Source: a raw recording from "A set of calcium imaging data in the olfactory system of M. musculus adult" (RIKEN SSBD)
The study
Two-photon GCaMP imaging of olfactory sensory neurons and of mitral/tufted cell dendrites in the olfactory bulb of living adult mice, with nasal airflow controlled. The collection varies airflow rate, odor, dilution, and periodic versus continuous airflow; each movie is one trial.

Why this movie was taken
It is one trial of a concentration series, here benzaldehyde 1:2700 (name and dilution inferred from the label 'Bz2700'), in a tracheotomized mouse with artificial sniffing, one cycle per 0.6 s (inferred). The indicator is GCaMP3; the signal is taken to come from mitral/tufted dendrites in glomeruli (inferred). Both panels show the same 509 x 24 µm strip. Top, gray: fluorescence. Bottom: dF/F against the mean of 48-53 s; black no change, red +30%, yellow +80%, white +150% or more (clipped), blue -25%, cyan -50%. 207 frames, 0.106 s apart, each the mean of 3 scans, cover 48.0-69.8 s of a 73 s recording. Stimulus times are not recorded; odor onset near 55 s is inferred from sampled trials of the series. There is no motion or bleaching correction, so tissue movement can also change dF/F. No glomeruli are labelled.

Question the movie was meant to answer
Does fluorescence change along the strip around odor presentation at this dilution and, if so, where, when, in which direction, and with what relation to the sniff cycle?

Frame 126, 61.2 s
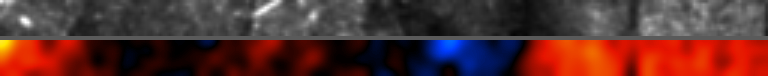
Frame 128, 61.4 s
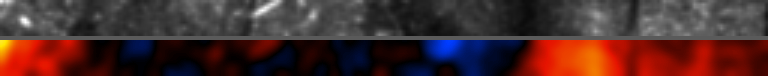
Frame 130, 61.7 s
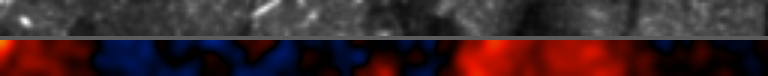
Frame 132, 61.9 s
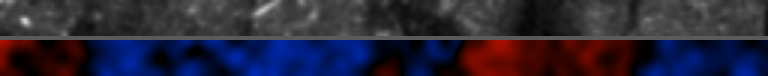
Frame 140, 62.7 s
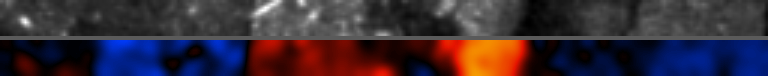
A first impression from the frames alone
Reciprocal switch: a glomerulus low and flat during odor becomes the most active one as its neighbours collapse. Seen: this stretch sits about 7% below baseline with almost no sniff ripple through the odor. It turns positive between 61.4 and 61.7 s, exceeds +50% by 62.3 s, and stays raised and sniff-paced to 69.8 s. Its clean-air swing before odor was only about 6% either way. Established knowledge: lateral inhibition among glomeruli and odor-offset responses around glomeruli are known. Inference: the post-odor drive is several times the pre-odor airflow drive, so simple disinhibition back to baseline cannot explain it. Rebound, an offset-type sensory input, or long-lasting gain after inhibition are candidates. The sharp borders and the several-second sniff-locked plateau are the unusual parts.

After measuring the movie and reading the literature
Glomerulus silent during odor surges when odor ends
In one recording from one mouse's olfactory bulb, one patch of nerve-cell branches that dimmed and lost its sniff rhythm while an odor seemed to be present lit up well above its starting level about 0.3 s after neighbouring patches began to fall, and stayed raised for the remaining eight seconds.

First, what is missing. This is one stretch, one switch, one trial. No other movie, valve trace, blank, red reference or sensory-axon image was available, so cause and repetition are untested.

Each glomerulus collects one receptor type's input onto mitral and tufted dendrites, and several here follow airflow without odor. Most stretches brighten at 55.4-56.0 s and begin to fall at 61.25-61.57 s; I infer that this is the odor period.

Columns 465-515 do the opposite, and the first reader's numbers hold. On the movie's own scale the stretch sat at -7% during odor, passed zero between 61.46 and 61.57 s, and reached +59% at 62.8 s. From 62.0 s, 73 of 74 frames exceed its highest pre-odor frame, and 14 of 14 sniff peaks after the switch exceed the largest of 11 before odor. Its ripple nearly vanished in odor, then about doubled against pre-odor. It began within about 0.3 s of the first neighbour falls, before R and L had reached baseline. In a scan of 96 blocks, 6 of 10 suppressed blocks overshot by more than +0.2, against 2 of 86 others, both touching this stretch. Lateral shifts are too small and texture is preserved. Averaging and blur would not create opposite neighbouring steps.

Several measurements go against a tidy reading. 'Reciprocal' fails: one glomerulus is raised both in and after odor. The adjoining tuft was more suppressed yet rebounded less, and depth and rebound are uncorrelated (r = -0.03, contiguous blocks). A constant change of gain is unsupported because the ripple/mean ratio depends on the detector offset. The excerpt ends with the stretch still raised, so its duration is open.

The best explanation is an offset response of an odor-suppressed glomerulus, about 55%, bulbar or sensory. The overshoot excludes mere return to baseline. The strong rival, about 32%, is lingering low odor exciting a very sensitive glomerulus that full odor suppresses; suppressed and non-monotonic glomeruli are documented (PMC11908152). The stretch did not brighten in the first odor sniff, which counts against it but does not exclude it.

Nearest known: odor-inhibited juxtaglomerular neurons that rebound (4 of 7) and OFF cells (PMC3578271), and occasional mitral off-responses (PMC4219419). What I did not find in the passages read is a sharply bounded, sniff-paced glomerular rise lasting 8 s. The source paper was not reachable and may show it. A real, clear example of a known kind; the other dilutions should test it first.

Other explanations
1) Residual low odor, about 32%: E as a high-affinity glomerulus suppressed at full dose and excited by traces. FOR: slow decline; non-monotonic and suppressed mitral/tufted glomeruli are documented, in a data set including benzaldehyde (PMC11908152); El was excited only in the first odor sniff and G2 misses one sniff at onset and offset, as a low dose might give. AGAINST: E did not rise in the first odor sniff (-0.08), and R, an early responder, is at baseline by 61.99 s. Neither excludes a much more sensitive E. Not tested: lower dilutions. 
2) Valve, flow or contaminated line at offset, about 6%. FOR: these glomeruli follow airflow. AGAINST: post against pre, ripple falls in G1 and R, is unchanged or slightly up in El, G2 and L, and doubles only in E. 
3) Chance spontaneous event, about 4%. FOR: n = 1; slow bumps at the far right near 53.3 and 64.3 s. AGAINST: E has no other step above 0.067. 
4) Motion, focus, bleaching, display, about 2%. AGAINST: G2 shifts <=0.2 px, E texture correlation 0.90-0.95, opposite signs side by side. Axial motion cannot be formally excluded. 
5) Plain return to baseline, about 1%: excluded by amplitude.

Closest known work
Nearest: PMC3578271 (opened, passages): OFF juxtaglomerular neurons tracking stimulus duration; 4 of 7 odor-inhibited neurons rebound above prestimulus rate. Same: suppression then overshoot, mouse bulb in vivo. Differs: single juxtaglomerular cells, OFF response described as transient. 
PMC4219419 (opened, passages): mitral cells occasionally show off-responses; none in almost 1000 external tufted cell-odor pairs. Differs: somata, not glomerular tufts. 
PMC6397952 (opened, passages): mitral/tufted units selective for concentration increments or decrements. Differs: single-unit spikes, concentration steps. 
PMC8127944 (opened, passages): mitral/tufted glomeruli; includes 1 s after the plume because inhibition can induce tufted rebound (citing Cavarretta 2018). Differs: short window. 
PMC11908152 (opened, passages): suppressed and non-monotonic mitral/tufted glomeruli; no offset analysis in passages read; supports rival 1. 
PMC3610170 (opened, passages): apparent offset responses from sniff bursts in awake mice; artificial sniffing removes that cause if the pump was steady. 
Left as new: only the combination of a sharply bounded glomerular stretch, sniff-paced, raised for 8 s after offset, in the passages read.

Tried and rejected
Motion: G2 registration <=0.2 px, texture preserved. Whole-region cross-correlation did give -0.45 px for E after odor, but the brightness pattern itself changed; still about 0.3 um. General airflow increase: rejected, ripple doubles only in E. Constant gain: not supported, depends on offset. Depth of suppression setting rebound: r = -0.03 over 10 contiguous blocks, no support. Strict reciprocity: broken by G2 and El. Sniff phase: all regions shift in a fit at one fixed frequency, E's extra shift not trusted. Gap at 522-540: inflated by a near-zero baseline, not used; scattered light probably explains small sniff-paced rises next to E (inference). 
Could processing have made it? Averaging 3 scans, 4 um blur, gamma and the fixed colour scale can change amplitude and soften edges; without offset subtraction the displayed dF/F is smaller than the gray one. None would create opposite steps in adjacent regions. The excerpt ends at 69.8 s with E still up, so its full duration is unknown, and events before 48 s (earlier stimuli) cannot be seen.

